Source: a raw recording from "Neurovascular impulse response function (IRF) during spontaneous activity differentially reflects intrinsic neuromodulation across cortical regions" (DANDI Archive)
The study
The authors use widefield imaging of dorsal cortex in awake, head-fixed mice to relate spontaneous neuronal activity, blood signals and neuromodulator release, while tracking pupil, whisking and body movement.

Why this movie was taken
It is one of many resting-state recordings, with no stimulus, not chosen for its content. Male Thy1-jRGECO1a mouse with a cannula; window over one hemisphere, anterior up (may be rotated or mirrored). Left: population neuronal calcium (jRGECO1a). Middle: norepinephrine (GRAB-NE). Right: total haemoglobin (blood volume; dilating vessels brighten). All show the same field as change from each pixel's clip median, brighter is more; black is outside the exposed cortex. Single cells are not resolved. A 54 s excerpt, 0.3 s per frame; middle and right panels are sampled every 0.6 s with one interpolated frame between. Fluorescence is corrected for haemoglobin absorption, but vessel artefacts can remain; no motion or bleaching correction was added. Ranges: calcium -6.5 to +13.6% dF/F, GRAB -3.7 to +4.1% dF/F, haemoglobin -2.5 to +5.2 µM. No spatial scale. Recorded behaviour: pupil mostly 42-52% of eye diameter, above this from about 42 s, highest (69%) at 46-48 s; movement high at 36-38 s and 42-48 s; whisking highest at 42-46 s.

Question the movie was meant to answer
How do spontaneous calcium, norepinephrine and blood volume vary across cortex and over time, and does their relation depend on arousal?

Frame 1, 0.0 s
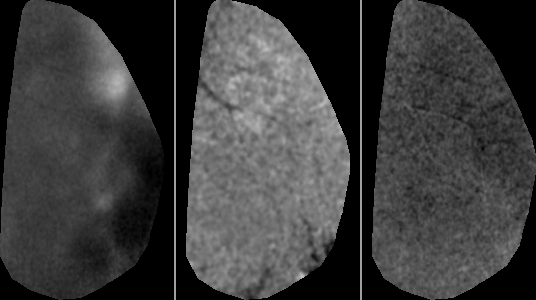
Pyramidal neurons across one hemisphere of an awake mouse's dorsal cortex are generating patchy spontaneous activity during a low-arousal period. Their pooled jRGECO1a calcium signal mostly reflects spiking and synaptic input in upper layers and their dendrites. Noradrenergic axons from the locus coeruleus branch widely through this cortex, and GRAB-NE reports the norepinephrine they release. Pial and penetrating arterioles supply the tissue. In other work, local activity dilates them after about a second, while norepinephrine can constrict them and also shifts neuronal excitability. The recording asks how these three signals vary together without a stimulus, and whether arousal alters their relation.

At this moment calcium is raised in an anterolateral patch, probably frontal motor or sensorimotor cortex, and in a smaller focus further back, while posterolateral cortex lies well below its median. Such confined contrast suggests separate local networks rather than one hemisphere-wide event. Norepinephrine is near or slightly above its median and fairly even, a little higher anteriorly; the dark branching lines follow vessels and are probably absorption artefacts. Total haemoglobin is close to or slightly below median, with no dilation matching the anterior calcium patch, though a single frame cannot show whether a delayed response will follow. The pupil is in its smaller range, consistent with quiet wakefulness.

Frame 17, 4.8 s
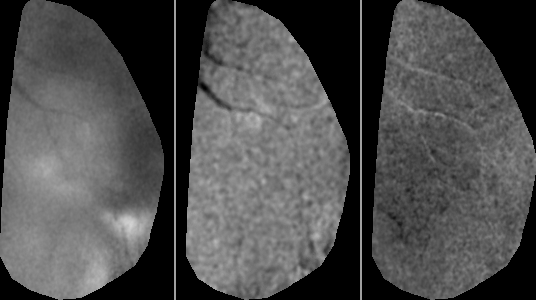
Pyramidal networks swing together between broadly active and quiet states, with local foci riding on top. Calcium jumps across much of the hemisphere to a peak at 1.2 s, sinks by 2.4 s, stays low to 4.2 s apart from a transient lateral patch at 2.7–3.0 s, then climbs again by 4.8 s. The strongest activity is now posterolateral, possibly auditory or lateral visual cortex, while anterolateral cortex is quieter. Recurrent excitation and thalamocortical drive probably recruit these populations, as in other quiet, awake mice.

Blood volume trails the first swing: haemoglobin peaks broadly at 1.8 s, about 0.6 s behind calcium, lingers in posterior vessels at 2.4 s, then falls by 3.3 s. That suits neurovascular coupling, though one cycle cannot establish it. At 4.8 s anterior vessels carry more blood while posteromedial tissue remains low, so the renewed activity has no matching dilation yet.

GRAB-NE swings too, but out of step with calcium. It rises weakly by 3.6 s, when haemoglobin is low, drops hemisphere-wide by about 1.4% within 0.6 s at 4.2 s although blood volume hardly changes, and is back near median at 4.8 s. So quick a drop and recovery is unlikely to be norepinephrine clearance; motion or correction residue is likelier.

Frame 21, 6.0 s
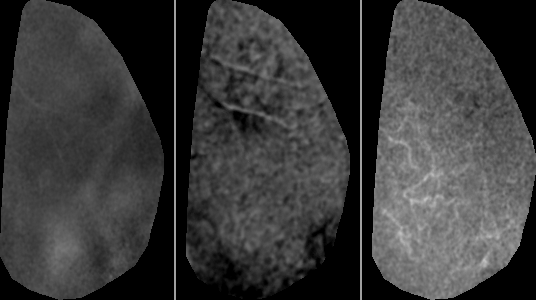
Pial arterioles in central and posterior cortex dilate as the pyramidal population falls quiet. Calcium, broadly raised at 4.8 s, collapses by 5.4 s; the posterolateral focus fades, and a weaker posteromedial patch, probably visual or retrosplenial cortex, appears by 5.7 s and persists. Meanwhile a tortuous arteriolar tree fills by 5.4 s, with haemoglobin rising in the tissue around it, and stays full at 6.0 s. This second activity-then-filling sequence strengthens the case for neurovascular coupling with a lag of roughly a second. The clearest filling is medial to the strongest calcium focus, perhaps because dilation spreads upstream along arteriole walls.

Anterior vessels instead lose their earlier blood signal. Their GRAB-NE contrast reverses there, as expected from residual absorption. GRAB-NE also dims across most of the cortex by 6.0 s, including anterior tissue where haemoglobin is not rising, so norepinephrine may really be falling. Waning constrictor tone could then aid dilation, but that is a guess.

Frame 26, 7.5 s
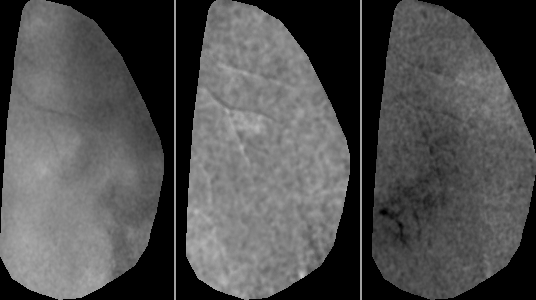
Arterioles that had just dilated now constrict. The posteromedial branch that was full at 6.0 s loses its haemoglobin signal by 6.6 s and falls below median by 7.2 s, along with nearby tissue. Its drive was withdrawn when calcium collapsed around 5.4 s, so relaxation past baseline fits a delayed neurovascular response.

GRAB-NE rises across the hemisphere over the same second, making constriction by norepinephrine conceivable. Falling haemoglobin could inflate that rise posteriorly. Anterior tissue brightens with little net blood change, so blood alone does not explain it, but the signal is mainly returning from its steep dip at 6.0 s to slightly above median while the pupil stays small, so new release is only a possibility.

Pyramidal neurons fire locally, then broadly: an anterolateral population, probably sensorimotor, is active from 6.3 to 7.2 s while posterolateral cortex stays quiet. By 7.5 s it subsides and calcium surges across medial and posterior cortex, too recently for vessels to respond. Haemoglobin rises modestly near the anterolateral focus, about a second after its onset, supporting local coupling.

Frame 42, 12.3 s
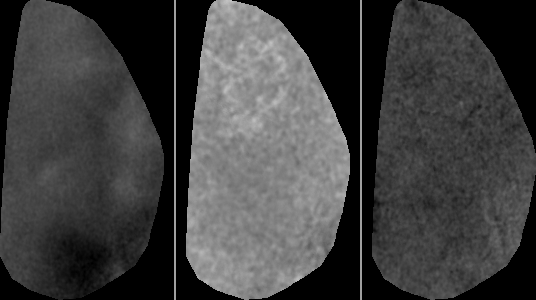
Pyramidal networks keep alternating between broad activity and quiet, and arterioles follow most of these swings. After the 7.5 s calcium surge, a transverse arteriole with its branches fills by 8.4 s as haemoglobin rises widely, again lagging by about a second. Calcium rises broadly again at 8.7–9.0 s with a strong posterolateral focus that is gone by 9.6 s; a separate, smaller lateral focus flickers at 9.9 s. By then most blood volume has fallen, reaching a trough at 10.2 s, though nearby lateral vessels stay raised longer. Central, anterolateral and posterior populations fire at 10.5–10.8 s, followed by modest central filling at 11.4 s. At 12.3 s calcium and haemoglobin are low, with posterior, probably visual, neurons most suppressed; withdrawn recurrent drive is a likely cause.

GRAB-NE plunges by 8.4 s, peaks at 10.2 s, dips at 11.4 s and rises again, opposing haemoglobin each time. Rhythmic release with vasoconstriction is possible, but the plunge, 2.7% within 0.6 s, seems fast for sensor unbinding, and fixed vessels and anterior rings flip contrast. In another mouse, a GRAB sensor that cannot bind norepinephrine shows similar vessel flips and smaller swings, so haemodynamic or motion residue probably contributes much of this.

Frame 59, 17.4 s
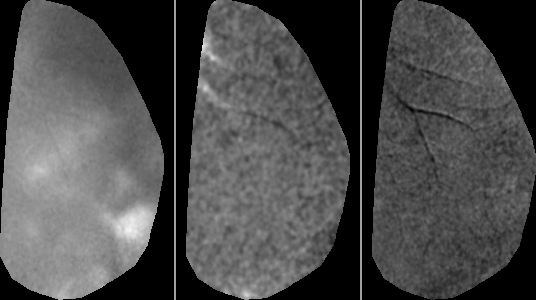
Pyramidal networks stay below or near their median for about four seconds, interrupted by two partial, local episodes, then fire together again. A rounded posterior area, probably visual cortex, recovers from suppression by 13.2 s. A central-to-lateral population, probably somatosensory, fires for about half a second around 13.8 s, and a posterolateral one at 14.7 s, with lateral foci at 13.2 and 15.0 s. The posterior area is silenced again by 15.6 s and still more at 16.5 s, while medial neighbours fall less; its sharp boundary suggests lost area-specific drive, perhaps thalamic. By 17.4 s calcium surges through medial and posterior cortex, strongest posterolaterally, as recurrent excitation probably recruits them.

Haemoglobin is lowest at 12.6 s, recovers to a small peak at 14.4 s, just after the central episode, and falls again by 16.2 s after the posterior silencing, fitting weak, delayed vascular drive. At 17.4 s it remains low, too early for dilation; paired dark and bright edges on anterior vessels suggest tissue movement rather than constriction.

GRAB-NE drops at 15.0 s, rebounds by 15.6 s, then drops at 17.4 s without a haemoglobin rise. Blood residue alone therefore does not explain it, but norepinephrine loss is still unproven.

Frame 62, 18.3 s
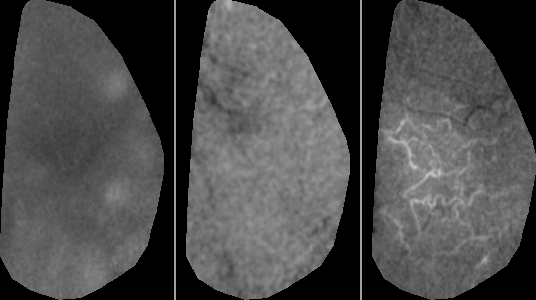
Central arterioles dilate as pyramidal neurons fall out of their broad surge. Calcium activity shifts before it ends: the posterolateral population weakens by 17.7 s while an elongated posteromedial focus, probably visual cortex, ignites and outlasts most of the collapse elsewhere at 18.0 s. By 18.3 s only weak lateral foci stand out, probably because recurrent drive has failed.

The arteriolar tree that filled at 6.0 s fills again by 18.0 s, then more posterior branches and a short posterolateral vessel join by 18.3 s. This repeats a lag of about a second or less. Anterior cortex, less active at 17.4 s, gains only about 0.5 µM of haemoglobin against nearly 2 µM centrally, which favours regional coupling. The medial tree still outdoes vessels near the strongest calcium focus, so arteriolar architecture or upstream conduction probably shapes the response.

GRAB-NE rises modestly by 18.3 s alongside haemoglobin, breaking their earlier opposition. Norepinephrine may be increasing, but anterior vessel contrast still flips, so release remains uncertain.

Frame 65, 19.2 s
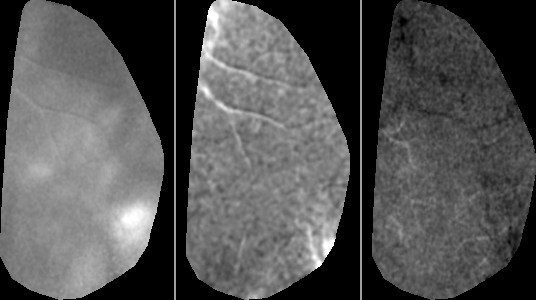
Pyramidal networks re-enter a broad active state within about a second of their collapse, and one posterolateral population comes to dominate it. Calcium begins rising at 18.6 s, and by 18.9 s anterolateral (probably sensorimotor), medial, lateral and posterolateral populations are active together, while the anterior pole stays quieter. By 19.2 s the hemisphere remains broadly active; the anterolateral focus and a neighbouring one weaken as the posterolateral population, possibly auditory or lateral visual cortex, sharpens and strengthens to about 13% dF/F at its centre. Local recurrent excitation or area-specific thalamic input probably drives it.

Arterioles run out of phase with this recovery. The central tree stays full to 18.6 s, then loses much of its blood signal by 19.2 s as haemoglobin falls across the hemisphere, a plausible delayed response to the 18.0–18.3 s collapse. The new posterolateral activity has no matching dilation yet.

GRAB-NE rises only slightly overall, mostly anteriorly and posterolaterally where haemoglobin falls, and anterior vessels flip from dark to bright between 18.6 and 19.2 s. Faint vessel lines also enter the calcium signal, so motion or blood residue is likelier than norepinephrine release.

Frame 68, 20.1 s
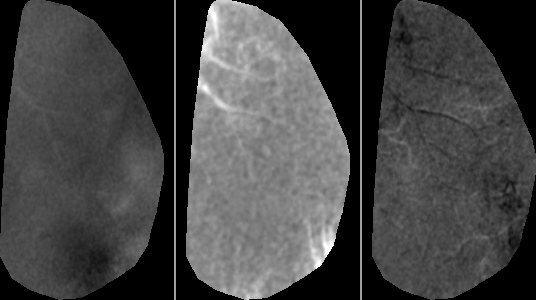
Pyramidal networks drop abruptly back into a quiet state, and the posterior area falls furthest. The strong posterolateral population loses about three quarters of its calcium signal by 19.5 s and nearly all by 19.8 s, and medial cortex falls with it, so whatever sustained it failed within about half a second. A band of neurons along the lateral edge stays modestly active, then wanes. By 19.8 s the posterior, probably visual, area falls well below its neighbours, and it deepens by 20.1 s. This repeats the area-specific silencing of 15.6–16.5 s, perhaps from lost thalamic drive or local inhibition.

Arterioles respond only weakly to the 18.9–19.2 s activity. Haemoglobin recovers slightly by 19.8 s and a posterolateral vessel stays visible, but blood volume then falls again while lateral vessels stay low. The brief drive, ending so soon, may explain the small dilation.

GRAB-NE brightens across the hemisphere by 20.1 s as haemoglobin falls. Norepinephrine may be rising, but anterior vessels still show opposite contrast in the two signals, so residual absorption probably contributes.

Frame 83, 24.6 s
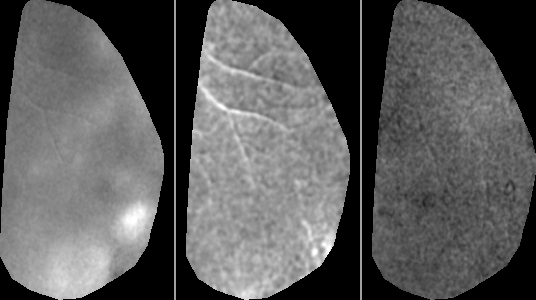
Pyramidal networks sink into a deep lull, then return in two steps, and the posterior area goes from most suppressed to strongly active. At 21.0–21.6 s calcium is low everywhere, and in the posterior area far below its neighbours. At 21.9 s central, posterolateral and posterior populations recover within about 0.3 s to moderate activity; anterolateral and posterior foci brighten at 22.8 s, and the network sags again by 23.7 s. A posterolateral focus emerges by 24.0 s and becomes intense, and by 24.6 s the posterior area fires strongly beside it. That sharp boundary in both directions suggests one area, probably visual, with shared thalamic or recurrent drive; rebound excitability may help.

Arterioles follow the first step. A posteromedial branch loses blood signal at 21.0 s, during the lull, then refills with the central tree by 22.8–23.1 s, about a second after the partial recovery. Haemoglobin falls again by 24.0 s after the sag, so the 24.6 s surge has no matching dilation yet.

GRAB-NE is raised during the lull, falls by 22.2 s and rebounds fully by 24.6 s. Anterior vessels flip contrast within 0.6 s while their haemoglobin barely changes, so motion or correction residue still obscures norepinephrine.

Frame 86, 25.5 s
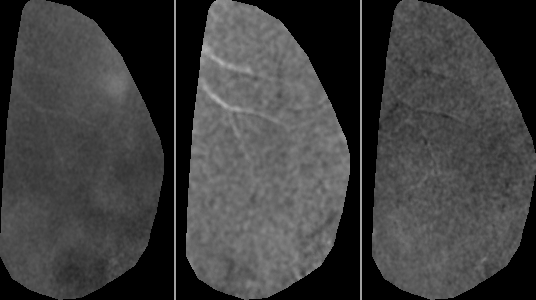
Pyramidal networks fall back into quiet, but areas drop out in turn over about a second. The intense posterolateral population loses most of its calcium signal by 24.9 s, whereas the neighbouring posterior, probably visual, area stays active through 25.2 s, then plunges below its surroundings by 25.5 s. This delayed, area-specific drop resembles the earlier silencing and suggests that each area's local recurrent or thalamic drive fails separately; inhibition or adaptation may contribute. Meanwhile a small anterolateral population, probably sensorimotor, stands out by 25.2 s and weakly outlasts the rest.

Arterioles respond only modestly to the 24.6 s surge. Haemoglobin rises slightly by 25.2 s, with a small posterolateral vessel appearing, then falls anteriorly and centrally by 25.5 s while posterior tissue stays relatively raised. That posterior bias suits regional coupling, though the full delayed response may still be coming.

GRAB-NE dips at 25.2 s and partly recovers, but posterolateral spots flip from bright to dark, so motion or blood residue remains likelier than norepinephrine change.

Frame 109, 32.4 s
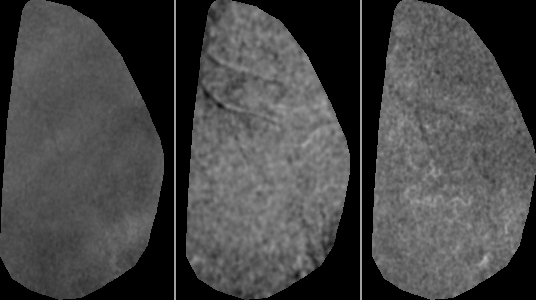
Pyramidal networks now silence by functional territory as well as through hemisphere-wide lulls. After broad activity at 26.7–27.0 s with an intense posterolateral focus, calcium falls by 28.2 s. Posterior, probably visual, neurons are suppressed at 28.5–28.8 s, fire with central and posterolateral populations at 29.1 s, then fall quiet again by 30.0 s, and the deepest general lull follows at 30.3–30.6 s. At 31.2 s the pattern splits: posterior populations fire, but anterior and lateral cortex and a round central patch fall far below median behind sharp borders. These are probably sensorimotor areas losing shared thalamic or recurrent drive. They mostly rejoin a broader surge at 31.5 s, and by 32.4 s calcium is nearly even.

Arterioles follow these swings: blood volume is low at 26.4–27.0 s after the preceding collapse, rises briefly at 27.6 s after the 27.0 s activity, and is lowest centrally at 31.2 s, about a second after the deep lull. By 32.4 s central and posterior arterioles refill while anterolateral tissue lags, matching the 31.5 s activity and supporting regional coupling.

GRAB-NE is high at each haemoglobin trough and low between them. Norepinephrine-driven constriction is possible, but anterior rings that reverse contrast still point to blood or motion residue. Posterior GRAB-NE also rises at 31.2 s, where haemoglobin falls less, so some release may be real.

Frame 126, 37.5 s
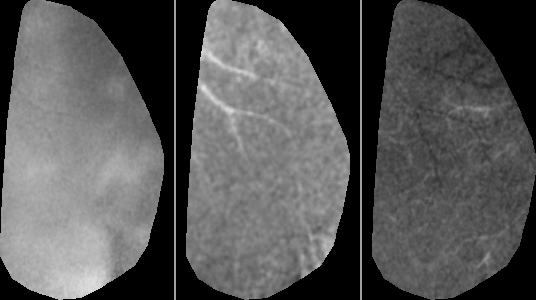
Pyramidal networks move from patchy silence through two broad waves, the second and stronger as the mouse moves (movement high at 36–38 s), before the pupil widens. At 33.3–33.6 s anterolateral, posterolateral and posterior populations are suppressed. A lateral focus, possibly auditory or secondary somatosensory, fires intensely at 34.8 s, then a smaller posterolateral one at 35.7 s as calcium builds to a first broad wave at 36.0–36.6 s. That wave lapses by 37.2 s, and at 37.5 s calcium rebounds within 0.3 s to high levels nearly everywhere except anterolaterally. The posterior, probably visual, area is now strongest, its lateral border matching the edge of its earlier silence. Movement-related input probably helps recruit these networks.

Blood volume supplies the clearest local coupling yet: lateral tissue fills by 35.4–36.0 s, about a second after its focus. Haemoglobin then rises more widely by 36.6 s, behind the first wave, and falls by 37.5 s as that wave lapses, leaving only a few lateral and posterolateral vessels raised; the new surge is too recent to have dilated anything.

Neuronal lapse therefore accounts for the fall without norepinephrine. GRAB-NE recovers broadly from its 36.6 s low, but its bright anterior vessels implicate motion or blood residue.

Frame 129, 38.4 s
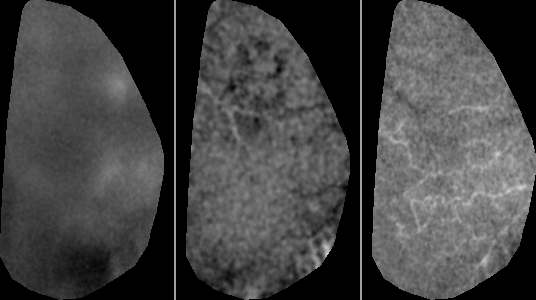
Arterioles across central and lateral cortex dilate as the pyramidal networks fall out of their movement-associated activation. The posterior, probably visual, area loses its lead by 37.8 s, while lateral and posterolateral populations intensify into oblique bands and a small focus at 38.1 s. By 38.4 s these collapse and the posterior area is deeply suppressed, going from strongest to weakest within a second; its local drive probably fails first. A small anterolateral population, probably sensorimotor, now stands out.

Haemoglobin bottoms out at 37.8 s, a delayed echo of the brief neuronal lapse just before the surge, then rises nearly everywhere by 38.4 s, filling the central tree and a long lateral arteriole. This follows the 37.5 s surge by about 0.9 s, the usual vascular delay, so blood volume can be falling while neurons fire and rising as they stop.

GRAB-NE peaks at the haemoglobin trough and drops as blood returns. The drop, nearly 2% within 0.6 s, is probably too fast for sensor unbinding alone, and its dark anterior rings and lateral vessels favour blood or motion residue.

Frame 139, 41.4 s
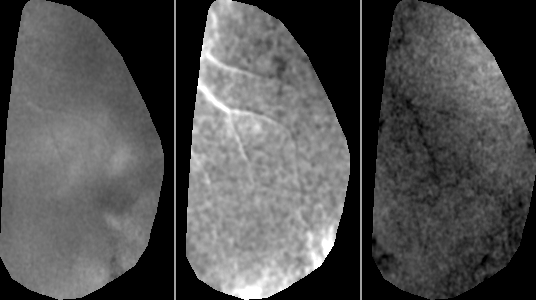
Arterioles across medial and central cortex constrict deeply as the pyramidal networks stay quiet. Calcium sinks by 39.3 s, with the posterior, probably visual, area lowest. By 39.9–40.5 s the central and posteromedial branches that had filled at 38.4 s carry far less blood, the central tissue about 2 µM below its median, fitting delayed withdrawal of neuronal drive. Lateral tissue keeps its blood volume longer, following the small lateral focus of 39.0 s.

An anterolateral population, probably sensorimotor, then fires at 40.5–40.8 s while lateral cortex is suppressed. By 41.4 s it has quietened and central populations are active; anterolateral haemoglobin rises above median only now, again about a second behind.

GRAB-NE climbs from 39.3 s to about 1% above median at 41.4 s. The climb is largest in posterior and posterolateral tissue that stays short of blood and absent in anterolateral tissue that has refilled, so the two signals still oppose each other and absorption residue could produce much of it. Some release ahead of pupil widening remains possible, since in other mice noradrenergic axons lead dilation by about a second [PMC5105162], and could deepen the constriction. Sharp bright anterior vessels still signal motion or blood residue.

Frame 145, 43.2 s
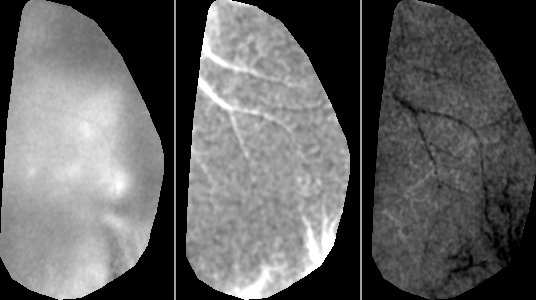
Pyramidal networks switch from a brief lull into strong activation as vigorous movement and whisking begin and the pupil starts to widen. Central calcium drops at 42.0 s, though the posterior, probably visual, area stays relatively active. From 42.3 s medial and central populations, probably sensorimotor, build steadily, with a sharp lateral border and intense central and posterolateral foci by 43.2 s. Movement and whisker feedback, plus arousal-related input, probably recruit them; lateral and anterior cortex rise less.

Blood volume is slow to follow. Fine posteromedial arterioles fill modestly from 42.3 s, but hemisphere haemoglobin is still slightly below median at 43.2 s, 0.9 s after calcium became broadly high, where quieter swings had already begun to fill. Anterolateral blood volume falls as its earlier drive wanes, and larger branching vessels, possibly veins, lose haemoglobin signal, deeply so posterolaterally.

GRAB-NE dips sharply at 42.0 s, then rises in every region to about 1.4% above median at 43.2 s, including central and anterior tissue whose haemoglobin has hardly changed. Blood residue explains only part of that. Norepinephrine release with arousal is therefore plausible and could be holding back dilation, although bright GRAB-NE along haemoglobin-dark vessels shows that residue persists.

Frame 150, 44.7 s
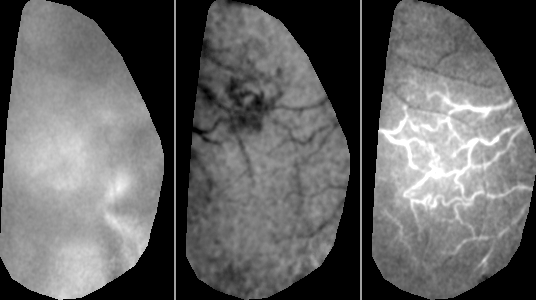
Arterioles across central cortex undergo the strongest dilation so far as a medial sensorimotor population fires intensely during vigorous movement and whisking. Calcium there jumps to about 13% dF/F by 43.5 s, holds that through 44.1 s, and eases by 44.4 s to its pre-burst level, still high at about 9%. Movement and whisker feedback probably combine with arousal-related drive. Posterior, probably visual, cortex also stays strongly active at about 9%, and a posterolateral focus with an oblique band strengthens by 44.7 s.

Branches entering from the medial and lateral edges, apparently joined centrally, fill by 43.8 s and keep filling. That onset is too early for the burst alone, so the 42.3–43.2 s build-up probably started it and the burst sustained it. Less active anterior cortex fills little, favouring regional coupling. Larger vessels that stay comparatively blood-poor support my earlier guess of veins.

GRAB-NE stays about 1% above median across the hemisphere through 44.4 s although blood volume is climbing, the opposite of what absorption residue would give, so norepinephrine is probably raised. Dilation this strong then shows that any constriction it causes is outweighed. By 44.7 s the signal drops as arterioles fill and darken in it, which is probably residue, as is the dark anteromedial patch that lacks matching haemoglobin.

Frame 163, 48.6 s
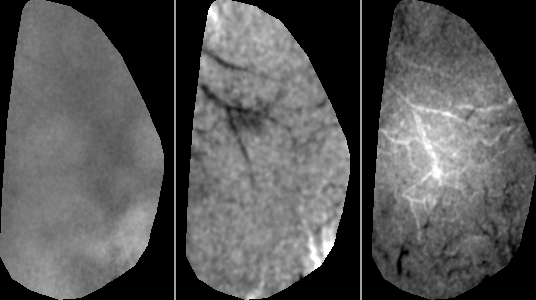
Blood from the strong arteriolar response now fills the veins, while the pyramidal networks sustain aroused activity and then fall silent. A second intense central sensorimotor burst at 45.3–46.2 s helps keep the arterioles full. Activity then shifts to posterior, probably visual, cortex at 46.5–46.8 s; a posterolateral band stands out from 47.4 s, and central and posterior populations fire again at 47.7–48.0 s. By 48.6 s, as movement ends, most calcium collapses; posterolateral neurons weakly outlast the rest.

As arterioles narrow from about 46.8 s, a straight oblique vessel and transverse anterior vessels, blood-poor at 44.7 s, become haemoglobin-rich. This delayed filling strengthens their identification as veins receiving the earlier inflow.

Posterior cortex still couples, but briefly: its haemoglobin, below median at 46.2–46.8 s, jumps to about 1.7 µM at 47.4 s, its highest so far, less than a second after its burst, then returns near median by 48.0 s despite renewed firing. Central blood volume stays 2.5–4 µM up throughout. Constriction by norepinephrine or diverted flow could cut the posterior response short. GRAB-NE is above median from 46.2 s even in blood-filled central tissue, so norepinephrine is probably raised around peak pupil size; its 47.4 s posterior dip coincides with blood filling and is probably residue.

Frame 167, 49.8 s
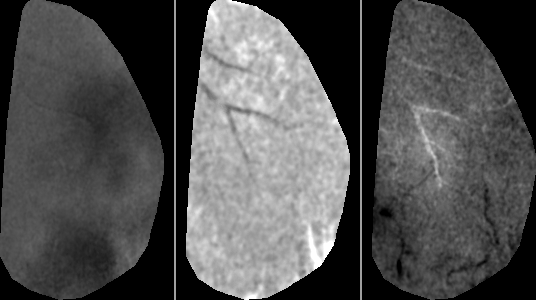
Pyramidal networks sink into deep quiet after the aroused bout, and arterioles narrow as that drive is withdrawn. The posterior, probably visual, area again falls furthest: it darkens by 48.9 s and becomes a sharply bounded low-calcium territory by 49.2–49.5 s, while posterolateral activity fades. Anterolateral populations, probably sensorimotor, also drop below median by 49.5–49.8 s, so areas still lose local or thalamic drive in turn.

Tortuous central, medial and lateral arterioles lose their blood signal between 49.2 and 49.8 s, about a second after the collapse. The straight oblique vessel, at its fullest around 49.2 s, and a transverse anterior one outlast them, supporting my reading of these as veins still draining the earlier inflow.

GRAB-NE climbs across the hemisphere to its highest level so far, about 1.8% above median at 49.8 s and more posterolaterally. Falling haemoglobin could inflate this, most of all posterolaterally, but anterior tissue also rises with its blood volume near median, and movement has ended. Lingering arousal-related norepinephrine, with the pupil still wide, is therefore the better explanation for most of it and could add to constriction. The fading dark central patch suggests motion or correction residue also contributes.

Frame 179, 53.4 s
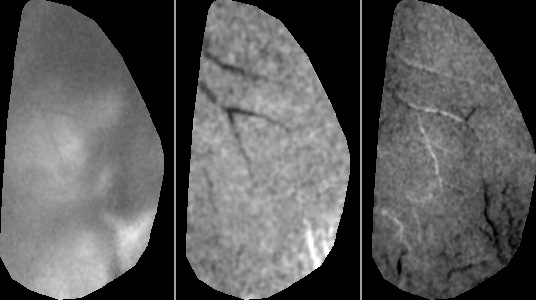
Pyramidal networks stay in post-arousal quiet for about three seconds, then fire together again. During the lull only confined populations act: lateral foci come and go, one becoming intense by 52.8 s alongside a weaker frontal focus. The posterior, probably visual, area stays deeply suppressed through 51.3 s and rejoins its surroundings by 51.6 s. Calcium turns up at 53.1 s, and by 53.4 s medial, central and posterior populations surge, strongest posterolaterally, while the lateral focus vanishes. Recurrent or thalamocortical drive probably recruits them.

Posteromedial blood volume bottoms out at 50.4 s, after the calcium collapse, then recovers, and a posteromedial arteriole refills from 52.2 s, before the surge and with only weak local calcium, so recovery from undershoot or waning constriction may contribute. Posterolateral tissue instead keeps losing blood until 52.8 s. The oblique vein drains gradually.

GRAB-NE stays about 1–1.6% above median through 52.2 s, seconds after movement ended and with hemisphere blood volume close to median. Neither motion nor blood residue readily explains that, so raised norepinephrine outlasting the bout is the likeliest cause, as the narrowing but still wide pupil suggests. Posterolaterally, low haemoglobin probably adds to it. The quick fall to a low at 52.8 s and rebound by 53.4 s again resemble residue more than clearance.

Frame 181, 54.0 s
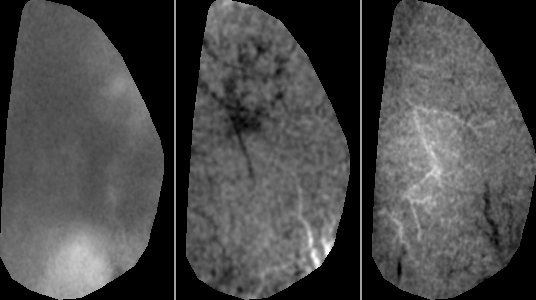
Pyramidal networks lose their broad surge within about 0.6 s, but the posterior, probably visual, area keeps firing. Central and posterolateral calcium fades through 53.7 s; by 54.0 s a rounded posterior focus dominates, with only a weak anterolateral population elsewhere. As at 25.2 s, this area outlasts its neighbours, so local recurrent or thalamic drive probably sustains it.

Central arterioles dilate during the collapse: the tortuous tree fills by 53.7 s and further by 54.0 s as surrounding haemoglobin rises, a plausible delayed response to the surge. Posterior filling is weaker, and a posterolateral vessel stays blood-poor. The straight oblique vessel changes little while the tree around it fills, so it still behaves like a slowly draining vein that the arteriolar branches merely cross.

GRAB-NE falls broadly, especially anteromedially. Norepinephrine may be declining, but this dark patch lacks matching blood gain and develops too quickly for clearance alone to be convincing, so correction or motion residue remains likely.

